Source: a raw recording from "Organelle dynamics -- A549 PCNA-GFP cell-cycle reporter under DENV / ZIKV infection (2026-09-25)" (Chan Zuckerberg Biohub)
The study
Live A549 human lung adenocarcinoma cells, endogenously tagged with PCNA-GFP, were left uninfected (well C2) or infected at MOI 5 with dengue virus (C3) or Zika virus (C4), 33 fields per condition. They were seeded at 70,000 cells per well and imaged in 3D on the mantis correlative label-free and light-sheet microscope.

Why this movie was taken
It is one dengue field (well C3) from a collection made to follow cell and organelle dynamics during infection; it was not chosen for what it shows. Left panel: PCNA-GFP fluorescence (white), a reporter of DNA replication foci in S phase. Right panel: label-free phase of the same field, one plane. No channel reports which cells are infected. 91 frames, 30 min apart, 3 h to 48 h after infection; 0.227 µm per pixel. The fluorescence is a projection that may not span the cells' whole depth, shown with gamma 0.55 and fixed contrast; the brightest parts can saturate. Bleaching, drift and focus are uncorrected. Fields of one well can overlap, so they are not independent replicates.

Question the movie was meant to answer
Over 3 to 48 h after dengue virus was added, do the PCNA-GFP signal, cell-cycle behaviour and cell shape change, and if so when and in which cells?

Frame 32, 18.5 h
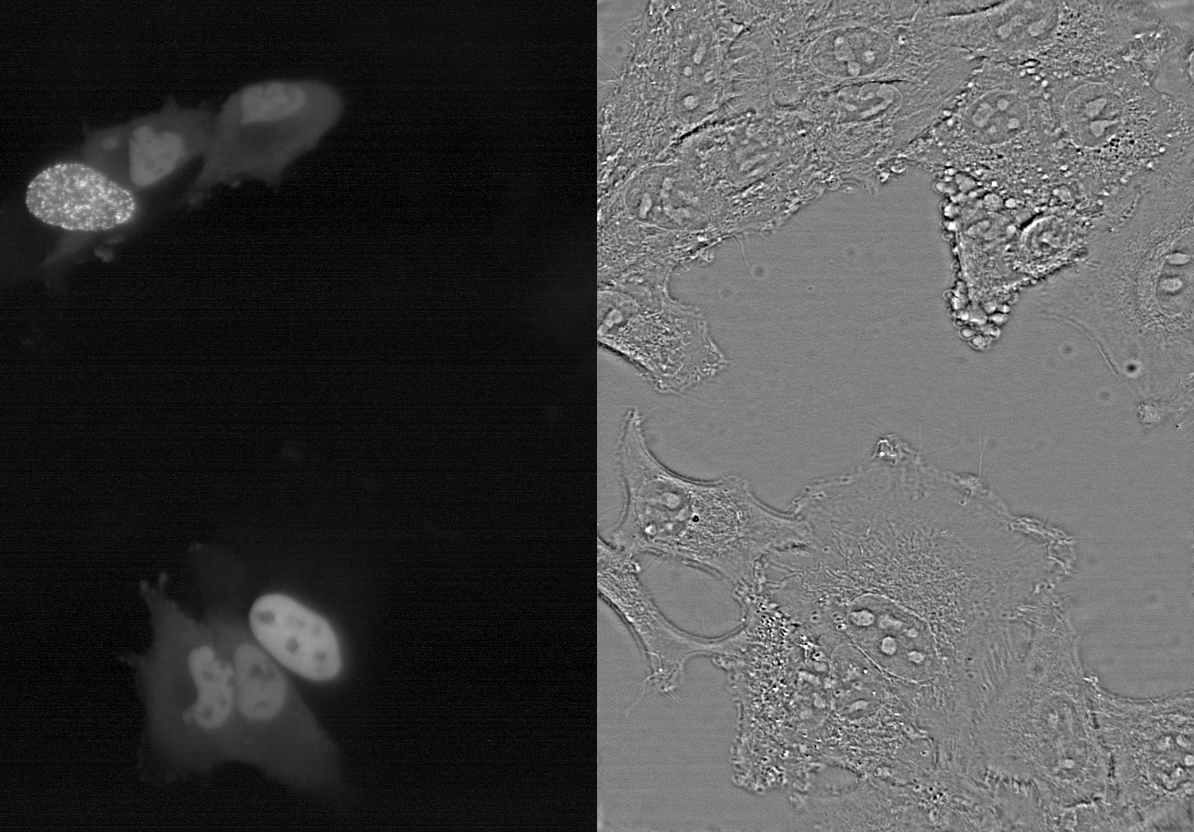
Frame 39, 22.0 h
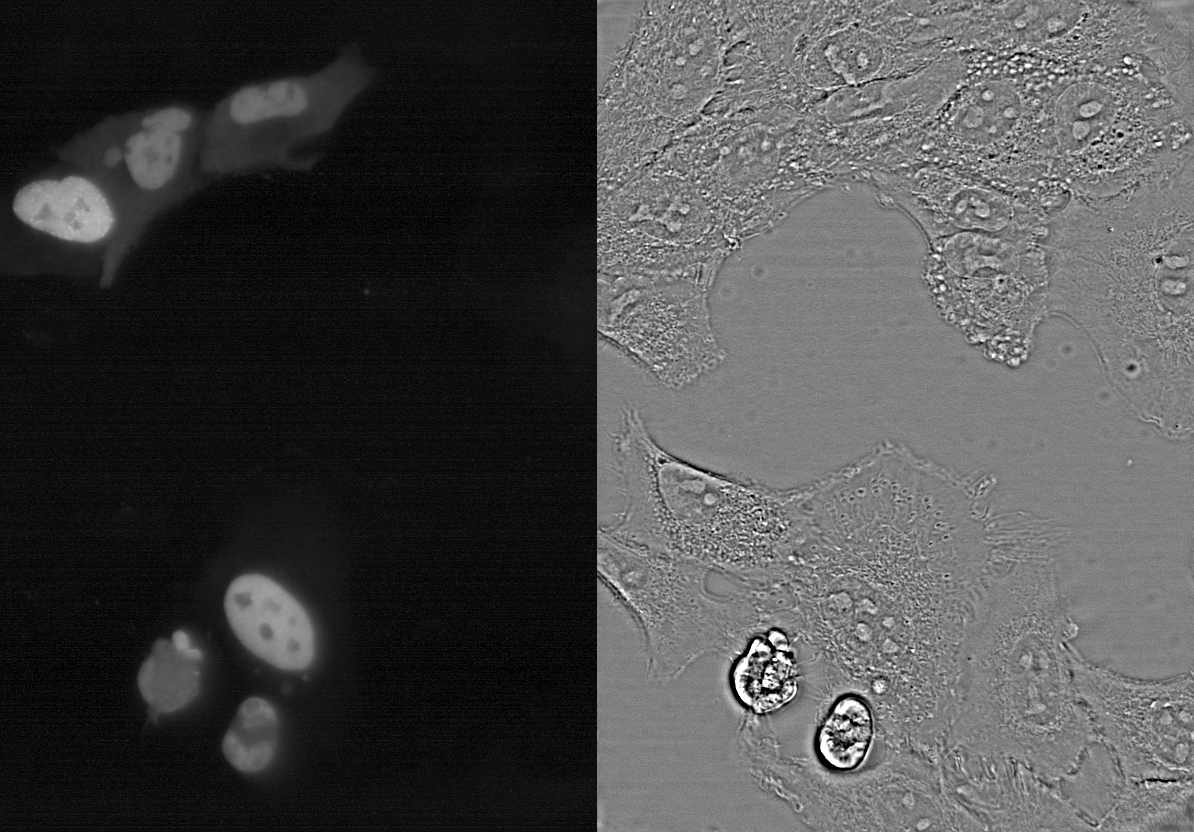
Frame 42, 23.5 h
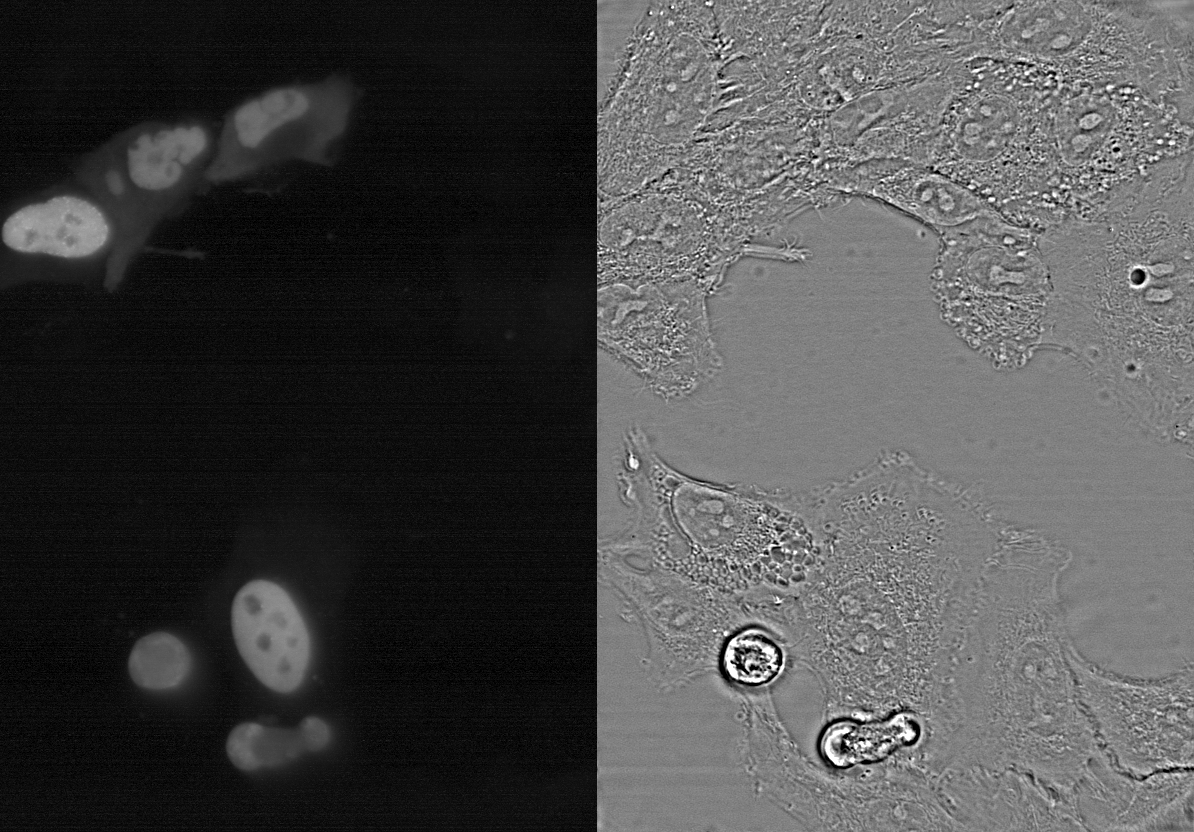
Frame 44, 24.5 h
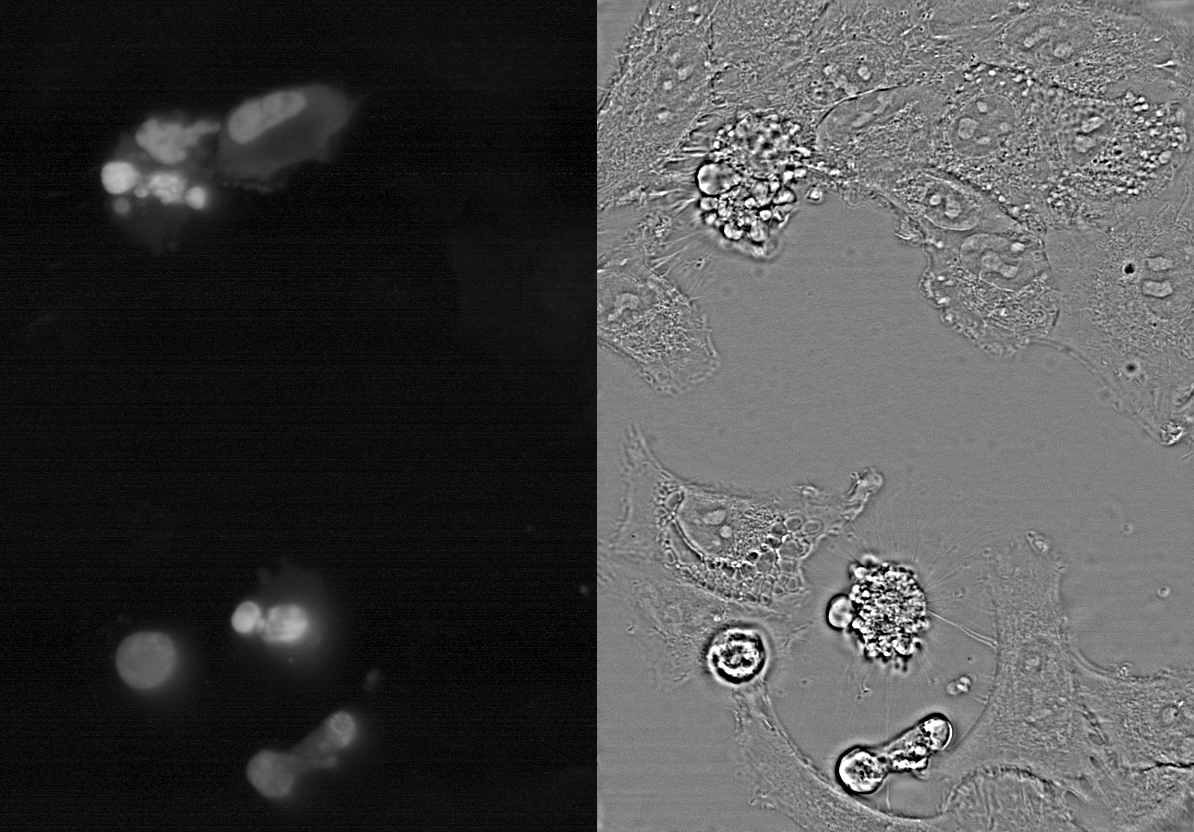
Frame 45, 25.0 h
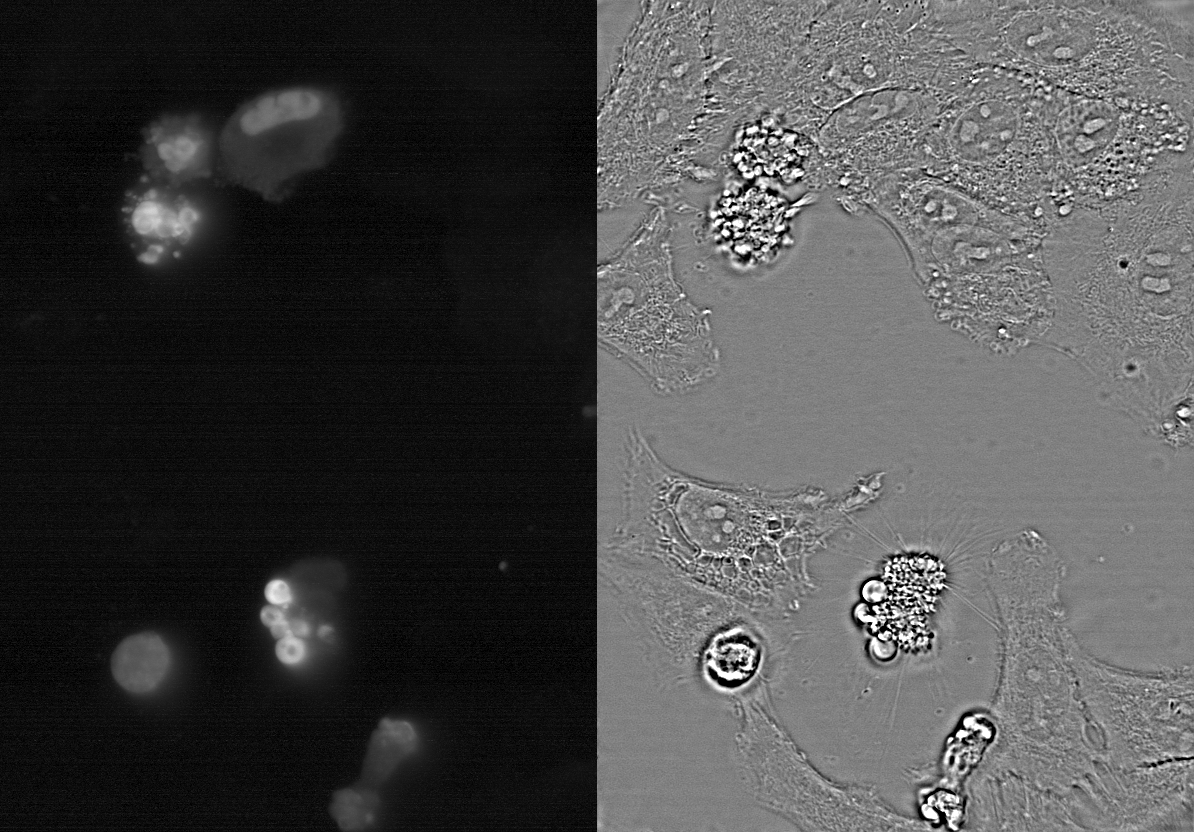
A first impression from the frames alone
A rounded, PCNA-poor, finely granular mass bends the nucleus into a crescent. Seen: a rounded area of lower PCNA-GFP lies in the concavity of the nucleus from about 18.5-19.5 h and is large and well outlined by 36 h. In phase it is finely granular with vesicles at its margin (28-31 h), so it is not a clear vacuole. Known: dengue concentrates remodelled ER near the nucleus. Inference: densely packed membranes could exclude cytosolic PCNA and press on the nucleus, making this a possible label-free sign of a replication compartment. A swollen Golgi/centrosomal region, aggregate or engulfed body is also possible.

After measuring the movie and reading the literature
Granular mass beside a bending nucleus, one cell
In one cell of a dengue-exposed culture, a rounded granular area poor in a soluble marker protein lay beside the nucleus for about 20 hours and the nucleus bent into a deep crescent around it, which resembles known virus-induced membrane compartments, but nothing here shows that the cell was infected and uninfected cells have similar pale areas without the deep crescent.

First, what could not be tested: there is no viral, ER or vimentin label and no 3D stack, so the replication-compartment reading is untested. The comparison that could be made, with uninfected fields, shows that the pale patch alone is not specific.

One cell carries the finding. It was born by division at about 15.5 h in the upper island. By 17.0 h its nucleus lies to one side and a paler patch of PCNA-GFP sits beside it. Up to 27 h this is unremarkable. Juxtanuclear pale patches of matching size and depth occur in both uninfected movies, and an uninfected daughter briefly had a kidney-shaped nucleus at 25.5 h. The early phase fits the normal cluster of organelles around the centrosome.

The later phase is more distinctive. From 28.5 h the area is rounded and finely granular in phase. Its radius, 2.5-3.4 micrometres at 18.5-27 h, reaches 5-6 at 33.5-36 h, though it was 4.0 at 17.5 h. Nuclear solidity falls from about 0.92 to 0.76 between 30.5 and 36 h and the concavity grows from 7 to 35 square micrometres; two segmentations agree. The PCNA dip is small. Because fluorescence is a projection, thinness or a tilted nucleus could alter the dip or the crescent, but the granular area and nuclear edge also appear in the single phase plane.

Two corrections: the vacuoles at 28.5-29.5 h ring nucleus and mass together; and at 36.5 h, when the unlabelled neighbour rounds up and detaches, the crescent relaxes although the mass remains. Crowding may have helped bend the nucleus. The cell blebs at 37.5 h.

The full form was seen in 0 of 5 other movies, including 0 of 2 dengue fields. Weaker examples appear in one dengue and one Zika cell. Nuclear concavity overall was no commoner in infected movies (27% and 33% in controls, 16-32% in infected).

The leading reading, at 0.45, is an organelle cluster becoming a flavivirus-type ER compartment. It rests on resemblance. The nearest paper, PMC8699624, describes a bean-like nucleus beside the Zika viroplasm and similar dengue toroids, but mature at 48 h. One-sided clusters are known in A549 (PMC13288479), and Japanese encephalitis virus membranes are already seen label-free (PMC11496782). An ordinary organelle zone (0.33) or vimentin/aggresome structure (0.14; PMC11647624) remains open.

The observation is confirmed in one cell; its cause is not. What is left as new is the time course and the PCNA dip. Staining dsRNA, NS3, calnexin and vimentin, with 3D nuclear shape across all 99 fields, would decide it.

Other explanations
1. Ordinary Golgi/centrosome/ER/mitochondria zone, enlarged as the cell rounds. For: present 1.5 h after mitosis; uninfected cells have juxtanuclear pale patches of 28-72 um2 and 13-24% depth, for instance 0295 frames 60, 68-72 and 0070 frames 52-59, 80, 89; a control daughter had a kidney nucleus at 25.5 h with concavity 23 um2, 2.9 um deep and solidity 0.87, on a larger nucleus. Against: that nucleus straightened by 26.5 h; no control cell inspected reached the target's lasting solidity of 0.76-0.82. Probability 0.33.
2. Non-viral aggresome, vimentin or stress-related clumping. For: vimentin fills nuclear concavities in cancer cells and is needed for TGF-beta-induced dysmorphia in A549; death follows. Against: present 20 h before death. Overlaps with the viral reading. Probability 0.14.
3. Engulfed cell or phagosome. For: corpses nearby. Against: no capture seen, present from 17 h, no bright wall, fine even texture. Probability 0.04.
4. Compression by the neighbour. For: crescent relaxes in the same 30 min frame in which the neighbour detaches. Explains the bend, not the mass; not exclusive of 1-3; about 0.4 that it contributes. The target cell also changed shape in that frame, so n = 1 cannot separate these.
5. Optical or projection artefact as the whole cause: 0.04; as a contributor to the dip or crescent depth, not excluded.

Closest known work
NEAREST: PMC8699624 (opened): ZIKV in SNB19 cells; ER condenses into one juxtanuclear spherical or toroidal viroplasm and the nucleus is 'typically distorted into a concave bean-like shape'; DENV-2 forms similar toroids, mature at 48 h. Same geometry; differs in cell line, antibody staining, fixed times.
PMC11496782 (opened): JEV in Vero; label-free phase contrast shows large perinuclear oval structures with NS3, KDEL and dsRNA signals in or around them, and bulky perinuclear areas at 24 h, filmed live. The label-free sign is thus already reported for a related virus.
PMC13288479 (opened): WNV and ZIKV in A549; one-sided, vimentin-caged, aggresome-like replication clusters. Same cell line; no DENV data in the passages read.
PMC10754076 (opened): flavivirus main replication compartments of 50-300 um2, live ER imaging; uninfected cells have perinuclear ER regions of similar area share but lower ER concentration.
PMC9640912 (opened): live DENV, perinuclear ER signal rises over hours.
PMC13517270 (opened): ZIKV NS3 alone makes a replication-compartment-like structure.
PMC11647624 (opened): vimentin in concavities of dysmorphic nuclei without virus.
PMC12968617 (abstract only): vimentin cage in DENV and ZIKV. PMC6249643 (abstract only): label-free holo-tomography of virus cytopathic effects.
LEFT AS NEW: only hour-by-hour bending and a PCNA 'negative stain' in one living cell of a dengue well, viral identity unproven.

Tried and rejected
Counting concave nuclei as an infection readout: solidity below 0.88 in 27% and 33% of control nucleus-frames against 16-32% in infected movies. Against a general effect, though the segmentation includes merged and S-phase nuclei.
Automatic pale basins: 36 detections in the two controls, 10 in the main movie, 7 in the other three infected movies. Inspected: many control hits are gaps between cells or nucleoli, but several are true juxtanuclear pale patches, so the patch alone is not infection-specific. Controls also hold more nuclei.
Persistent-concavity search: recovered the target at 33-36 h, so it can see the case; it also missed the weaker ZIKV cell, so it is not sensitive to mild forms.
Radial rim test: target enclosed on 53-100% of rays; DENV 0269 17-58%, ZIKV 22-83%, control daughter 53-72%: no clean infected/control separation.
Vacuoles as the mass's own margin, and a clear vacuole: both rejected.

